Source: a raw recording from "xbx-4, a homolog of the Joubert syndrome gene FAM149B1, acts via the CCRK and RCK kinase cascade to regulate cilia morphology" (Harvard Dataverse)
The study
The authors study XBX-4, the worm homolog of the Joubert syndrome protein FAM149B1, in sensory cilia. They filmed GFP-tagged XBX-4 in amphid, phasmid and AWA cilia of live wild-type worms and dyf-18 mutants (DYF-18 is the worm CCRK kinase), to make kymographs and measure particle velocities.

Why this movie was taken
It is one of the wild-type AWA recordings. The collection includes both movies used for kymographs and movies filed as not moving or discarded, so particle movement should not be assumed. The field is a live head, imaged at the cilia of the AWA olfactory neuron. Grey is XBX-4::GFP (488 nm), expressed from a gpa-4-derived AWA promoter (promoter and tag order inferred from the file name); dendrites and autofluorescence may also show. Single plane, 512 x 512 px, 0.133 µm per pixel; 429 frames, 0.301 s apart, 0 to 128.7 s. No stimulus is recorded; age, immobilisation and orientation are unknown. Lightly smoothed, fixed contrast, gamma 0.56, no bleach correction; the brightest spots may clip. The stack was probably motion-aligned, so shifting black edges and whole-image jumps or rotations can be artefacts.

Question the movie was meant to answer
Where is XBX-4::GFP in wild-type AWA cilia, and does any of it move along them; if so, in which direction and how fast?

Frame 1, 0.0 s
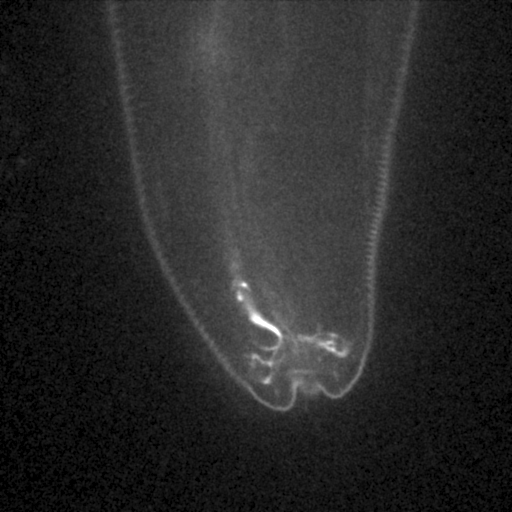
The system is an AWA olfactory neuron, one of a left-right pair, whose dendrite runs to the nose and ends in a cilium. In other work, each AWA cilium has a single base and a short stalk that splits into a spray of up to about 80 fine branches embedded in sheath glia; the branches spread dorsally and ventrally into the lips on either side of the lateral one (PMC3965213). This gives a large membrane for odour receptors such as the diacetyl receptor ODR-10. Cilia make no protein of their own, so intraflagellar transport (IFT) supplies them: kinesin-2 motors carry trains toward the tip and dynein-2 returns them. This recording asks whether XBX-4, the FAM149B1 homolog, rides along these tracks or simply resides there.

At the start, XBX-4::GFP is already inside the cilium and unevenly distributed. It is brightest in a thick stalk about 5 µm long, and weaker in thin, curling branches toward the mouth. A dimmer branched array lies across the midline. It is most likely the other half of the same cilium: no second dendrite leads to it, and another wild-type recording shows one AWA stalk sending branches right across the nose. The second AWA is not excluded. Two compact spots lie about 3 to 4 µm behind the stalk, in the dilated dendrite ending, probably the vesicle-rich periciliary compartment found at worm cilium bases; they could be vesicles, base-associated pools or aggregates. The dendrite is only a blurred, out-of-focus band, so its XBX-4 content cannot be compared with the cilium's. The cuticle outline is probably autofluorescence. One frame cannot show transport; the brightness marks accumulation, not movement.

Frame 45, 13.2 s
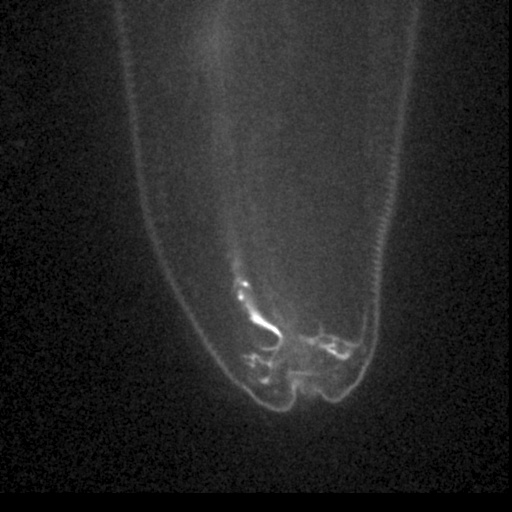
The AWA neuron keeps XBX-4::GFP in the same places over these 13 seconds, which points to a large resident or slowly exchanging pool. The thick stalk stays the brightest part, and the two spots behind it remain about 1.8 µm apart and fixed relative to it. A particle moving steadily at typical worm IFT speeds, roughly 0.5 to 1 µm/s in other cilia, would have covered 6 to 13 µm, so these spots are not trains in continuous transit. They are more likely docked or aggregated material near the ciliary base. The stalk's signal is saturated here, so trains passing through its brightest part could not be seen.

The branches across the midline now show more of their arrangement, including a thin process running back several micrometres beside the body wall. It strengthens gradually over the whole interval while the head shifts and tilts, so this process, probably another AWA branch, most likely came into focus; growth or filling with XBX-4 that fast is unlikely.

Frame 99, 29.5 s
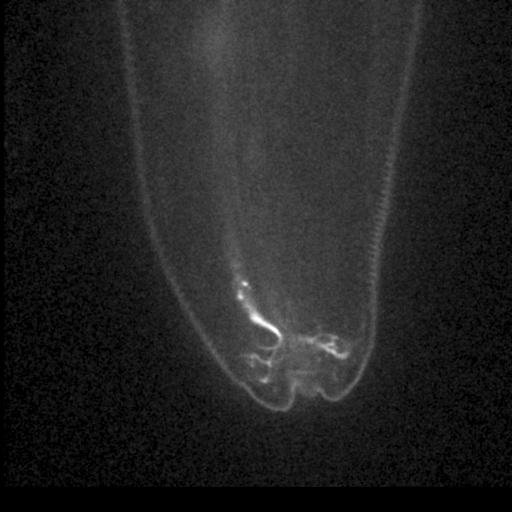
AWA holds its XBX-4::GFP distribution for another 16 seconds: the stalk remains the brightest compartment, the thin distal branches carry less, and the same two spots stay behind the stalk at the same spacing. That persistence, now about 30 seconds, strengthens the case that the spots are anchored or aggregated material near the ciliary base, and that any exchange in the stalk is roughly balanced.

The thin process beside the far body wall fades to about half its contrast, with a small recovery on the way, while its neighbouring branches stay connected and shift slightly. This supports a process slipping out of focus as the head moves, rather than one retracting or losing XBX-4. Cilium, surrounding tissue and cuticle all dim slightly together, as expected from bleaching.

No travelling particle can be followed here, but this does not exclude IFT, because the core of the stalk is still saturated and would hide passing trains.

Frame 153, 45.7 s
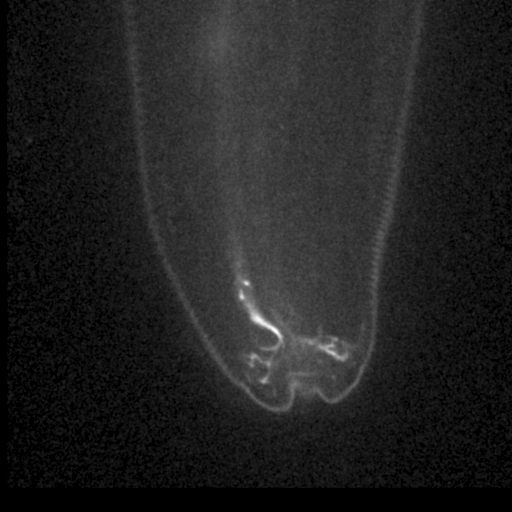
The AWA neuron still holds XBX-4::GFP in the same compartments after about 46 seconds. The stalk keeps its shape and strong signal, and the two spots behind it remain just under 2 µm apart. The rear spot stays compact while the one nearer the stalk looks slightly elongated, a change too small to call transport. In other cilia, freely diffusing soluble proteins cross several micrometres within seconds, so spots this durable are probably bound, aggregated or membrane-enclosed.

The stalk is the brightest part, but a thicker process packs more fluorescent protein into each pixel, so its true XBX-4 concentration may be closer to that of the thin branches.

The head tilts briefly between about 34 and 42 seconds and then largely returns. The process beside the far body wall nearly vanishes during the tilt and then partly comes back. A short spur nearer the midline, already present beforehand, weakens and recovers in the same way. Branches that fade and return together with head movement are passing through focus rather than retracting and regrowing. No directional particle movement is resolved.

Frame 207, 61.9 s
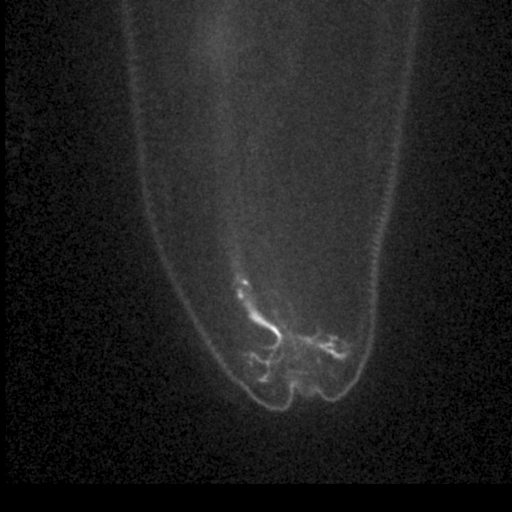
The AWA neuron still keeps XBX-4::GFP throughout the cilium after a minute, while the plane of view drifts slowly through its branches. In the near branches, the clumpy distal signal begins to give way to thinner, sharper branches joined to a common stem, beside which a faint curved branch remains visible. Very faint processes running back from the stalk's bend, near the midline, become somewhat clearer; they are probably AWA branches lying mostly out of plane, though their origin cannot be traced. Meanwhile the process beside the far body wall is almost lost. Such opposite changes in different branches fit a small roll or focal shift better than remodelling or XBX-4 redistribution.

The two spots lose about a quarter of their brightness and the stalk somewhat less, with little broadening, more than the surrounding tissue loses. Bleaching of GFP is the simplest reading, although a slow net loss from the base cannot be separated from it.

Some brighter clumps on the branches may be folds or stretches running through the focal plane rather than cargo. The two spots keep their spacing, consistent with anchoring, and no particle can be followed in either direction.

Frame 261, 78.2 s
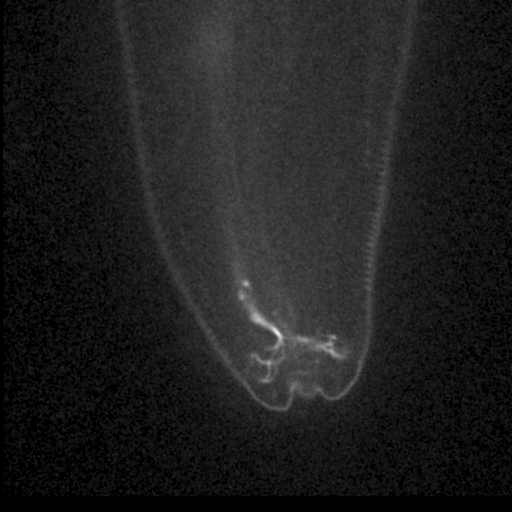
AWA still keeps XBX-4::GFP along the whole cilium, with no visible directional transfer between its parts. The stalk stays the brightest part, though dimmer by about a sixth. The two spots behind it keep their spacing, under 2 µm. The rear spot is compact, while the one nearer the stalk has lost about a quarter of its brightness and blurred into its surroundings without travelling.

The array across the midline now shows its layout more clearly: a nearly continuous stem, about 4 µm long, splits near the body wall, while some of its small distal loops fade. The cuticle's ridges on that side sharpen over the same interval, so a gradual focal change is more likely than XBX-4 filling the stem.

This view supports assigning that array to the same AWA cilium as the bright stalk. Its stem points back toward the stalk's bend and no separate dendrite is visible, as expected if one cilium sends branches to both sides of the nose. A faint gap leaves the connection unproven.

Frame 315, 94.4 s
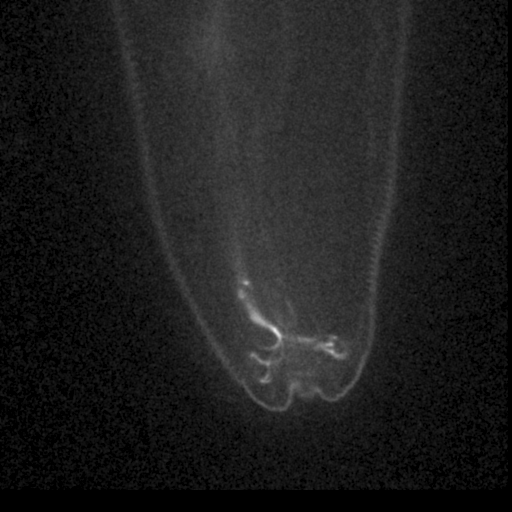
AWA keeps its XBX-4::GFP distribution while the head around it bends slightly. The body wall behind the nose goes from nearly straight to gently bowed over these 16 seconds, probably because weak muscle contraction is flexing an incompletely immobilised worm. The stalk and the two spots behind it hold their arrangement, so the spots now appear tethered for over 90 seconds.

The bend brings other parts of the cilium into focus. The stem toward the opposite body wall now runs almost to the stalk's bend, nearly closing the earlier gap. This strengthens the view that both branch sets belong to one AWA cilium, although overlap in projection could still mimic a junction. Beyond the stem, the fork sharpens and a faint loop appears at its end, while a faint process behind the bend, near the midline, becomes clearer. Branch coverage on both sides of the nose would give one neuron a large receptive membrane.

No particle can be followed along stalk or stem, so transport remains unresolved.

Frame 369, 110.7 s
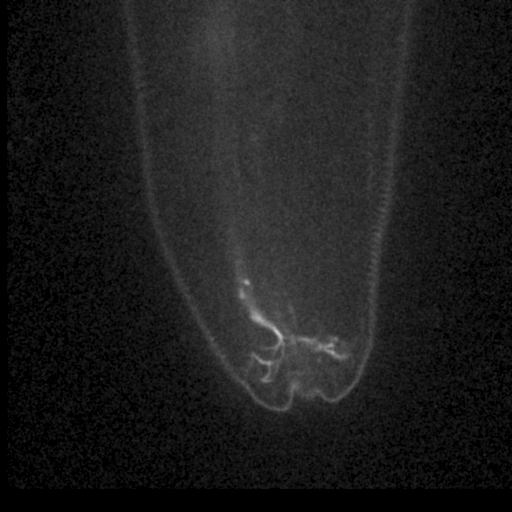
AWA keeps its XBX-4::GFP in the same compartments for another 16 seconds while the head continues to flex or roll slowly. The body wall on the stalk's side shifts inward and becomes slightly indented near the nose, and the cilium tilts through the focal plane with it.

The near branches now show more of their wiring: thin processes run from the stalk's bend toward the mouth and approach the distal fork, while the hook beside them fades. This supports the fork being fed from the same stalk. The stem toward the opposite wall stays sharp along its length, and faint signal persists in the gap between it and the bend. That link flickers from frame to frame, so its strength in any single view means little, but its persistence favours one cilium with branches on both sides; overlap in projection, or a second AWA, remains possible.

The two spots keep their spacing, now for about 110 seconds, consistent with tethering. No directional XBX-4 movement is resolved.

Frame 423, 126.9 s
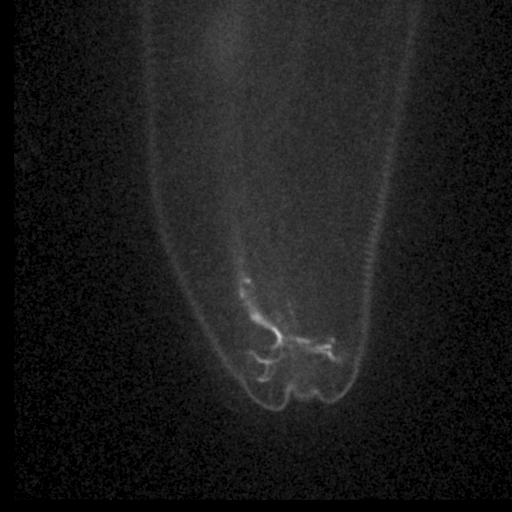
AWA is close to the end of the recording with XBX-4::GFP in the same compartments as at the start, as expected of a large resident or slowly exchanging pool. The head keeps flexing or rolling: its wall on the stalk's side moves further inward and the head's outline at the nose narrows by about 3 to 6 percent, so the plane of view is probably leaving its widest section. The branches change with it. The hook beside the stalk's bend fades further, while the curved and straight processes linking the bend to the near fork both persist, again supporting a shared stalk. The opposite stem's terminal fork stays sharp as its outer loop fades, and faint signal spans much of the gap to the bend.

Behind the stalk, both spots dim by about 15 percent and their spacing is unchanged within about 0.1 µm. Faint curved arms flank the gap between them, around a darker centre, as could already be made out earlier. The spots may therefore be bright parts of one membrane-bound swelling at the dendrite ending, seen edge-on, rather than two separate aggregates; overlap could mimic this.

No directional XBX-4 movement is resolved. With the stalk no longer saturated, trains that were both frequent and bright should be visible frame by frame, but faint or infrequent IFT would still be missed.

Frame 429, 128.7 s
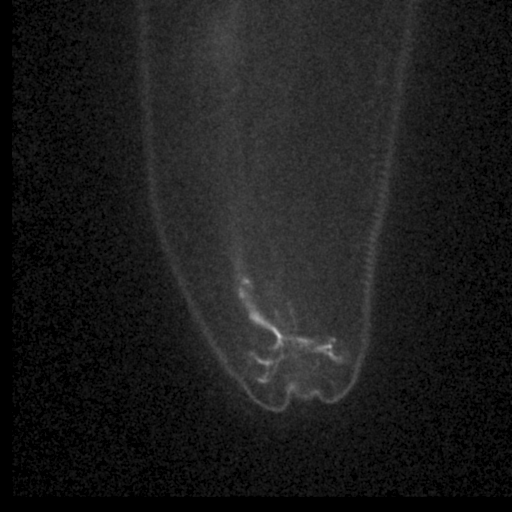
AWA keeps its XBX-4::GFP pool in place through these last 1.8 seconds, and the system does not visibly change. Followed frame by frame, the faint link from the stalk's bend toward the opposite stem, the two thin processes running backward near the bend, and the processes feeding the near fork all flicker in and out without any of them growing or disappearing. One backward process spans about 4 µm and the other is shorter. This repeated visibility of the same faint paths makes them real structures near the limit of detection, and favours one branched AWA cilium with arms on both sides of the nose, though overlap remains possible.

Behind the stalk, the paired spots still look like parts of a curved outline around a darker centre, consistent with a membrane-bound swelling.

At typical IFT speeds, a train would advance only 0.15 to 0.3 µm per frame here, so it could be followed between consecutive frames, yet none stands out. This short window cannot exclude faint or infrequent XBX-4 transport against the resident pool.

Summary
AWA extends its dendrite to a branched cilium at the nose, whose large membrane serves odour detection. Cilia in general import their proteins, and IFT can carry cargo out and back. In this movie XBX-4::GFP fills the stalk and fine branches from 0 s and keeps this layout to 128.7 s, consistent with a large resident or slowly exchanging pool. Two spots in the dendrite ending behind the stalk stay about 1.8 to 1.9 µm apart throughout, so they are probably tethered. Faint curved arms join them at several times, perhaps the rim of a membrane-bound swelling.

Visible branches change slowly: the near fork looks simpler and sharper from about 62–78 s, the stem across the midline becomes clearer, and faint signal in its gap to the stalk's bend gradually strengthens. A process beside the far wall comes and goes during the first minute. The head tilts and bends meanwhile, and its outline narrows by roughly 6 to 9 percent, so a shifting focal plane explains this better than growth. Cilium, body background and cuticle all dim smoothly, suggesting bleaching. After 33 s the stalk and dendrite ending lose nearly half their signal, and background and cuticle about 30 percent, so a slow net loss from the base cannot be excluded.

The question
The movie answers partly. Location is clear at 0, 29.5, 78.2, 110.7 and 128.7 s: XBX-4::GFP lies in the stalk, near and opposite branches, and spots behind the stalk. The stalk is brightest, but its thickness may explain some of that. The dendrite is out of focus, so its share is unknown. The opposite branches most likely belong to the same AWA, because AWA cilia normally send branches both dorsally and ventrally (PMC3965213) and no second dendrite is seen.

No convincing directional movement appears at the full frame rate, so I give no direction or speed. The stalk is saturated until about 30 s. After that, frequent trains (one every 2 to 3 s) each adding about 5 percent to the stalk's local signal should have shown, or about 10 percent in the branches; the stalk has only a weak excess in the outward direction, too close to noise to count. The same analysis does reveal movement elsewhere: outward streaks at about 0.8 µm/s in the stalk of another wild-type AWA recording, and strong trains at about 0.6 µm/s in a dyf-18 mutant. XBX-4 can therefore move in AWA cilia, and here faint or infrequent transport may be hidden by the resident pool and shifting focus.

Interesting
1. The spots may be the rim of a swelling at the ciliary base, such as the periciliary membrane, where XBX-4 could wait before entry. Confidence is low to moderate, since overlap could mimic a rim. Co-imaging transition-zone and periciliary markers in z-stacks would place it, and FRAP would test exchange.

2. One AWA appears to cover both sides of the nose, with thin processes also running backward near the bend (faint early, clearer from about 78 s). Confidence is moderate: anatomy and another recording agree, but the junction here is faint and flickers. Labelling a single AWA by mosaic expression and taking z-stacks would decide.

3. XBX-4 reaches the fine distal branches, so it is not confined to the base and could act along the cilium. Presence is fairly certain, but function is a guess, and overexpression could spread it. Endogenous tagging, with a ratio to soluble and membrane markers, would test true enrichment.

